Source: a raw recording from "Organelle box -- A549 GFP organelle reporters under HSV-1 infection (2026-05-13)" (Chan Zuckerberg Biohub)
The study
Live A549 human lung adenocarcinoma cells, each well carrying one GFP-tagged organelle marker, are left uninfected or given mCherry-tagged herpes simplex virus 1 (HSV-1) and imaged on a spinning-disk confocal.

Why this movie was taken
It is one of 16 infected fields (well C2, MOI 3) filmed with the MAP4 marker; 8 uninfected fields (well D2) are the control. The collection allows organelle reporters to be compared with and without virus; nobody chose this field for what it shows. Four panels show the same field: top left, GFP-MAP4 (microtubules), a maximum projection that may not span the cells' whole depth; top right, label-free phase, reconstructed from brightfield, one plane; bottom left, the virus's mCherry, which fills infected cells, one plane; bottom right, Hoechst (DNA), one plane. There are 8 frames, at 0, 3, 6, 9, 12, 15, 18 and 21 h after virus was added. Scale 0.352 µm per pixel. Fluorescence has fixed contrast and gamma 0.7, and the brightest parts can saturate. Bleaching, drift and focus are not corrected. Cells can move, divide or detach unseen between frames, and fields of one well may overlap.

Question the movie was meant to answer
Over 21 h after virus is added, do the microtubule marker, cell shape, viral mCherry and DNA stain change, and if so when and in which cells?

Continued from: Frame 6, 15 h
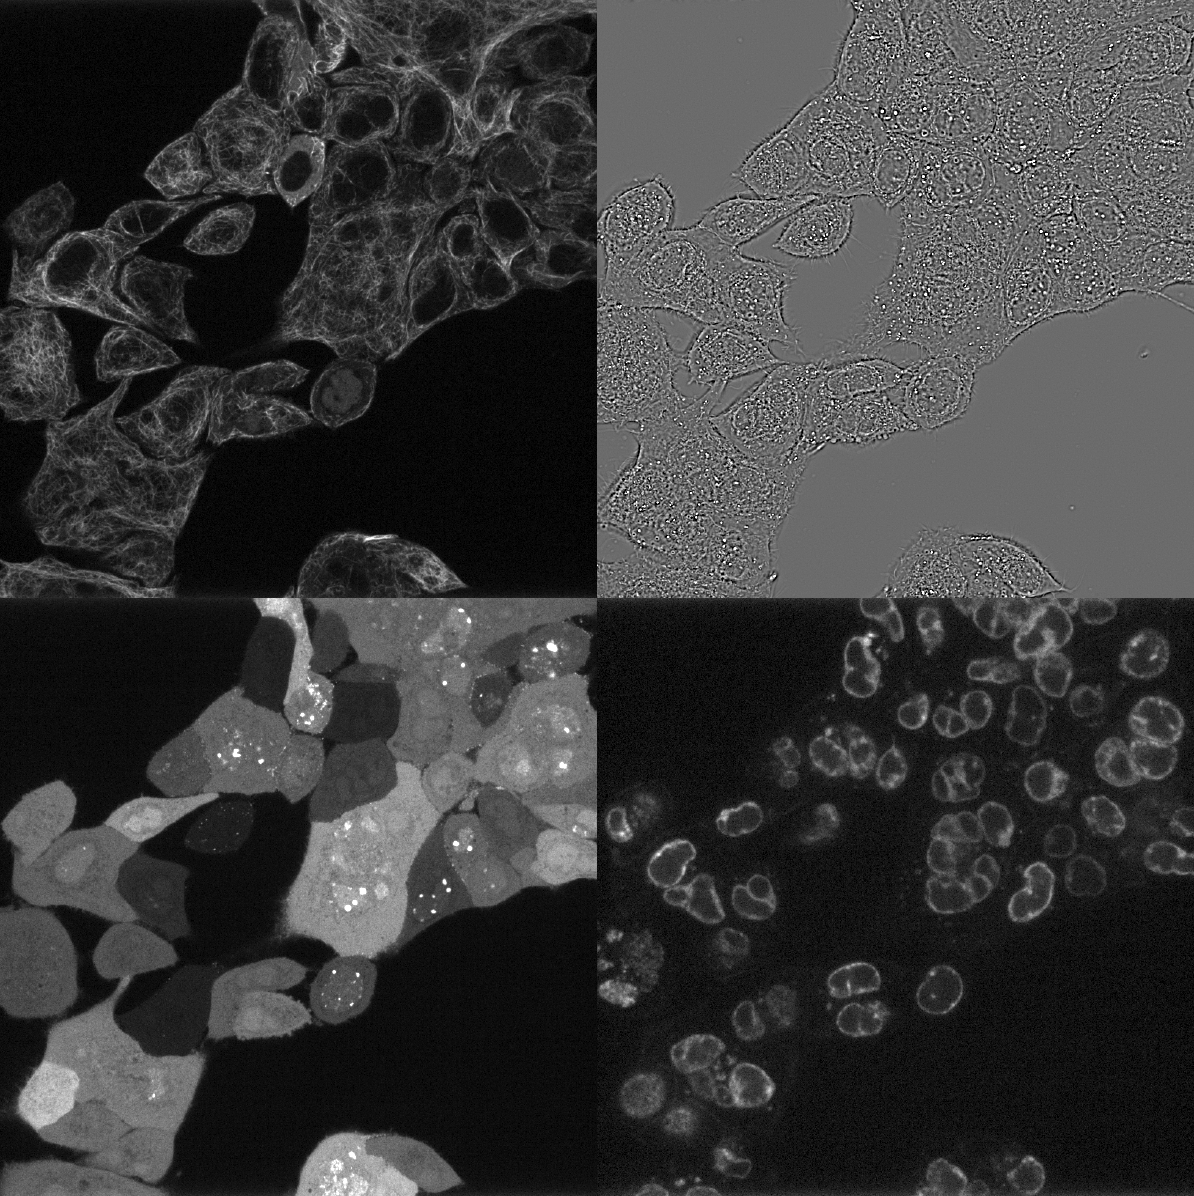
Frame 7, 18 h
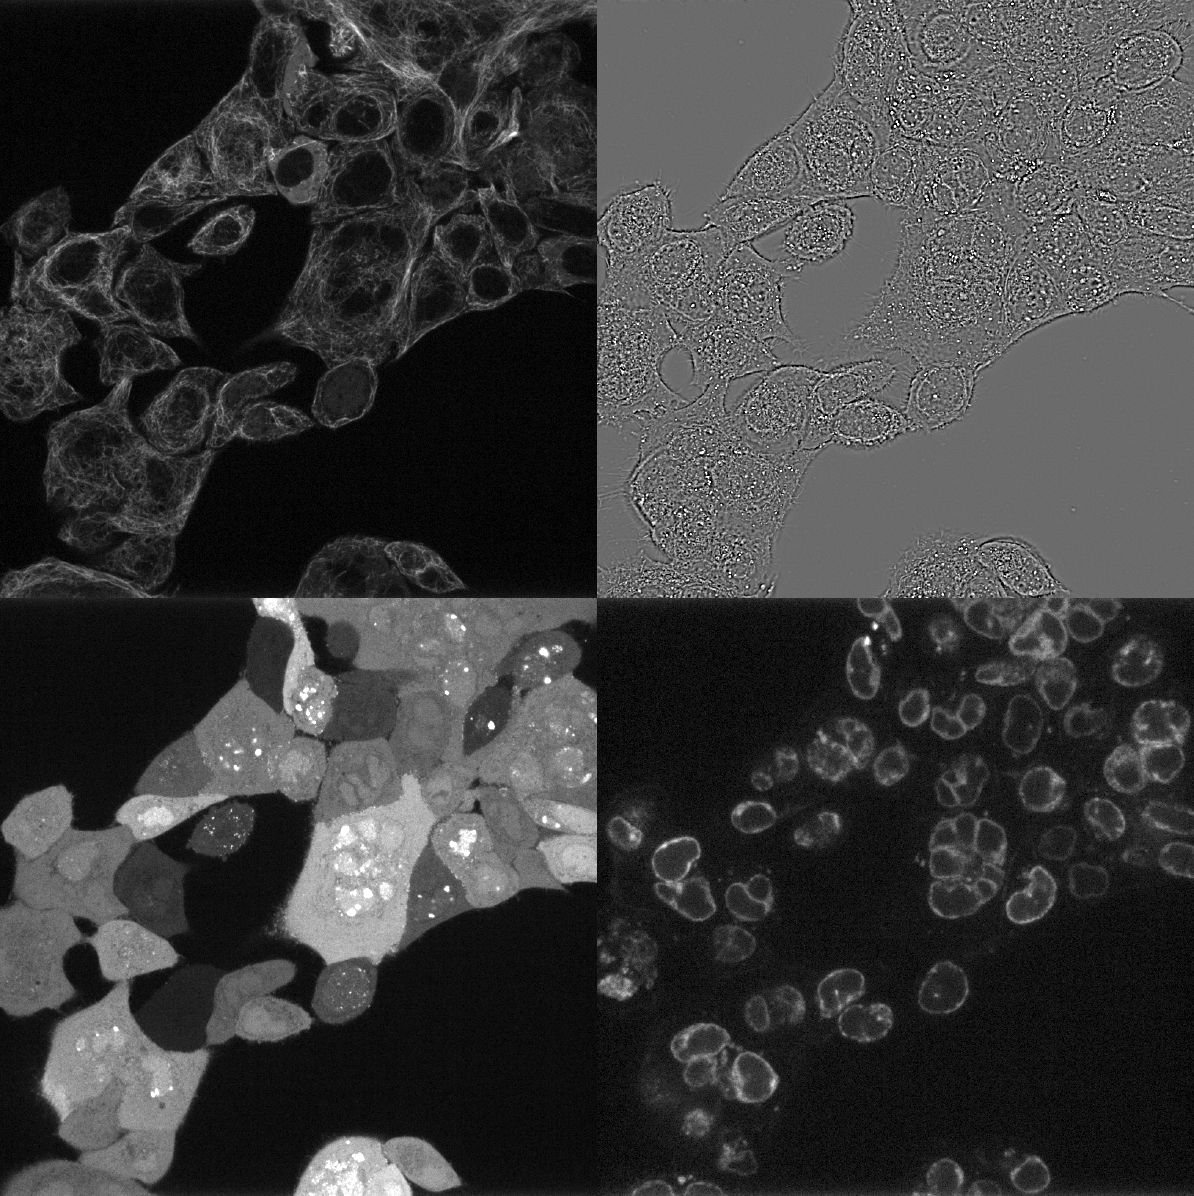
Cell fusion is now the best explanation for a second event, in the broad cell at lower left. At 15 h a small, very bright cell had a sharp border against it; now that border is gone, the large cell has brightened throughout, and only a bright corner remains. Cytoplasmic mixing would do this, and the summed mCherry of the group did not fall, as it would if the bright cell had left. Overlap in one plane is not excluded, and the small cell's nucleus is no longer in focus.

In the first fusion candidate, about seven nuclear profiles have drawn into a closed rosette, with mCherry heavily concentrated over them. MAP4 filaments now curve around the cluster, so microtubules and motors are probably gathering the nuclei, as in other syncytia.

MAP4 changes still differ between cells. The compact chain-end cell keeps a thin rim and a more evenly filled nuclear area. The island-edge cell has lost nearly all visible filaments, leaving smooth cytoplasmic MAP4 around a nucleus that still excludes it, while its mCherry has risen by more than half since 15 h. Filaments persist elsewhere. The dimmest chain cell holds only weak mCherry, little changed since 15 h, yet one of its nuclei has a hollow, rim-stained pattern, so weak reporter does not mean uninfected.

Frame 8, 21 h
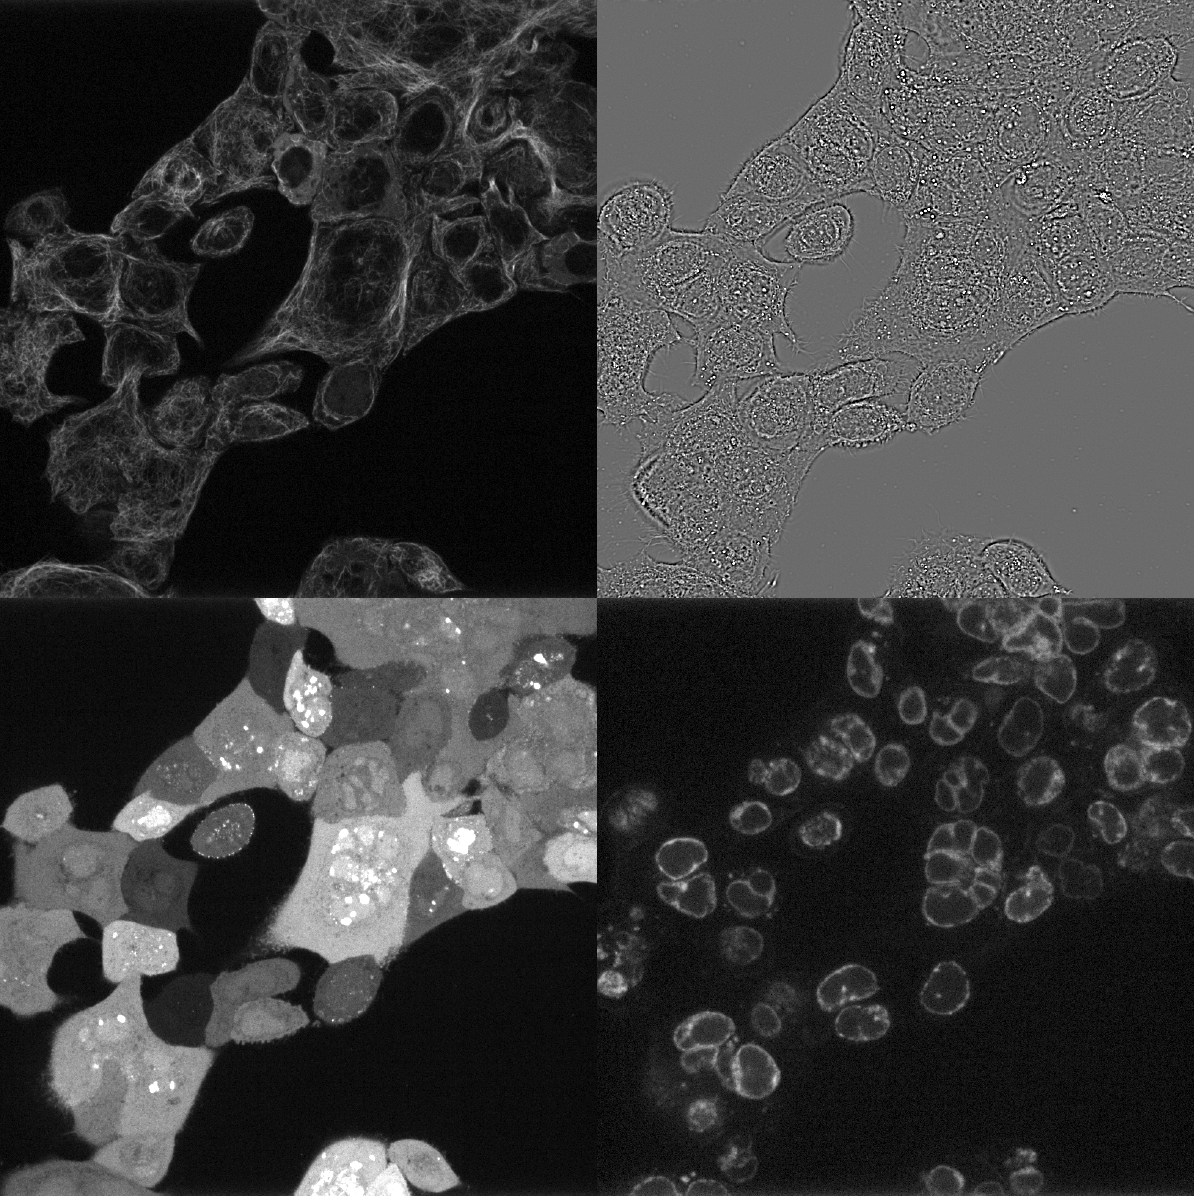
Late infection is still spreading microtubule loss to more cells, and mCherry beads now ring one of the last cells to be infected. In the isolated compact cell in the gap, mCherry-dark until 12 h, puncta now line nearly the whole margin; the chain-end cell has a few. These could be virus-laden vesicles reaching the surface or reporter left at retracting edges; the frames cannot show egress, and similar beads edged an island cell from 9 h.

In the lower-left syncytium the bright corner has evened out, supporting cytoplasmic mixing. At the island's upper edge, the very bright cell's extension has broken from the part above and remains as a crescent on the punctate cell. Their mCherry difference has narrowed from about 1.4-fold to 1.2-fold, so fusion is possible, but diffuse MAP4 stays mostly in the crescent. In the first syncytium the rosette persists while MAP4 has thinned over the nuclei and bundled around them, so filaments are probably displaced.

MAP4 haze now surrounds a dark nucleus in the cell above it, suggesting further local microtubule loss, while most cells keep filaments. At far left, the cell that rounded at 9 h stays spread but retracts between attached arms, and its upper neighbour looks rounder. The dimmest chain cell is still weakly positive, about threefold above background, so infection ends the movie uneven in strength rather than absent from any cell.

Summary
HSV-1 expresses its genes and copies its DNA in the nucleus, while microtubules normally carry capsids and position organelles. At 0–3 h these A549 cells formed spread, motile islands with filamentous GFP-MAP4, textured interphase nuclei and no mCherry beyond a trace in one cell at 3 h. By 6 h a minority expressed mCherry, some nuclei had Hoechst pushed to rims and strands, probably by replication compartments, and cells had drawn apart. Expression spread to most cells by 9 h and to all by 15 h, at different times in neighbours. Many mCherry puncta grew or multiplied, but their nature is unknown.

From 12 h the large triangular cell probably fused with neighbours, and by 18–21 h its nuclei formed a rosette encircled by microtubules. A second fusion, at lower left, is supported by a sharp mCherry border at 15 h that later vanished; a borderless, crowded area at the top of the island may be another. Rounding was partly reversible, and some separated cells touched again. From 15 h a few cells had diffuse MAP4 and fewer filaments, while most kept networks.

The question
Largely answered for this field: all four readouts change. mCherry is at background at 0 h, barely detectable in one cell at 3 h, in about a fifth of the cell area at 6 h, 70% at 9 h, nearly all at 12 h and all from 15 h. Hoechst moves to the nuclear rim from 6 h, first mostly in mCherry-positive cells: rim-bright nuclei rise from 17% of those measurable at 6 h to 80% at 21 h (10–36 nuclei per frame), against 0–8% in two uninfected fields. Cell cover falls from 62% at 3 h to 51% at 9 h, then stays near that, while both uninfected fields kept spreading. The retraction is therefore linked to infection, although some of the first cells to shrink had no detectable mCherry. Multinucleate merging appears at 12–21 h. MAP4 rearranges with shape from 6 h, then turns diffuse in a few cells at 15–21 h. Mean MAP4 and Hoechst signals also fall further than in the uninfected fields, so bleaching explains only part of the dimming. Only two control fields were compared, and 3 h gaps leave exact onsets uncertain.

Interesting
1. Microtubule loss does not follow mCherry level alone. The bright syncytium keeps filaments, while the dimmer chain-end cell has diffuse MAP4 over its nucleus at 15–21 h; the island-edge cell, itself bright by 18–21 h, has it around a dark nucleus. ICP0 disperses microtubules in Vero cells (PMC2882321), but here loss is late and patchy. Infection stage or nuclear leakiness may matter more than reporter amount. The pattern is fairly clear, the cause unsure. Tubulin, lamin and ICP0 staining with z-stacks would test it.

2. About six nuclear profiles were already clustered in the syncytium at 12 h; another joined by 15–18 h and the ring closed as MAP4 came to encircle it. The cluster grew rather than shrank, from about 780 to 1,200 µm². Dynein may gather the nuclei, or crowding may confine them. Clustering is clear, fusion likely, mechanism a guess. A large, bright cell in another infected field also has several nuclei inside a MAP4 ring. A membrane dye would confirm fusion; dynein inhibition or nocodazole added after fusion would test the mechanism.

3. One chain cell turns weakly mCherry-positive between 9 and 12 h, then levels off at about three times background beside much brighter neighbours, keeping MAP4 filaments. It did not escape infection: one nucleus has rim-stained chromatin. Viral expression is known to vary widely between single cells (PMC6570482), and cell-cycle stage is one cause (PMC5750403). A low plateau is clear, its cause is not. ICP4 staining, viral-DNA FISH and a cell-cycle reporter would separate restricted infection from a weak reporter.

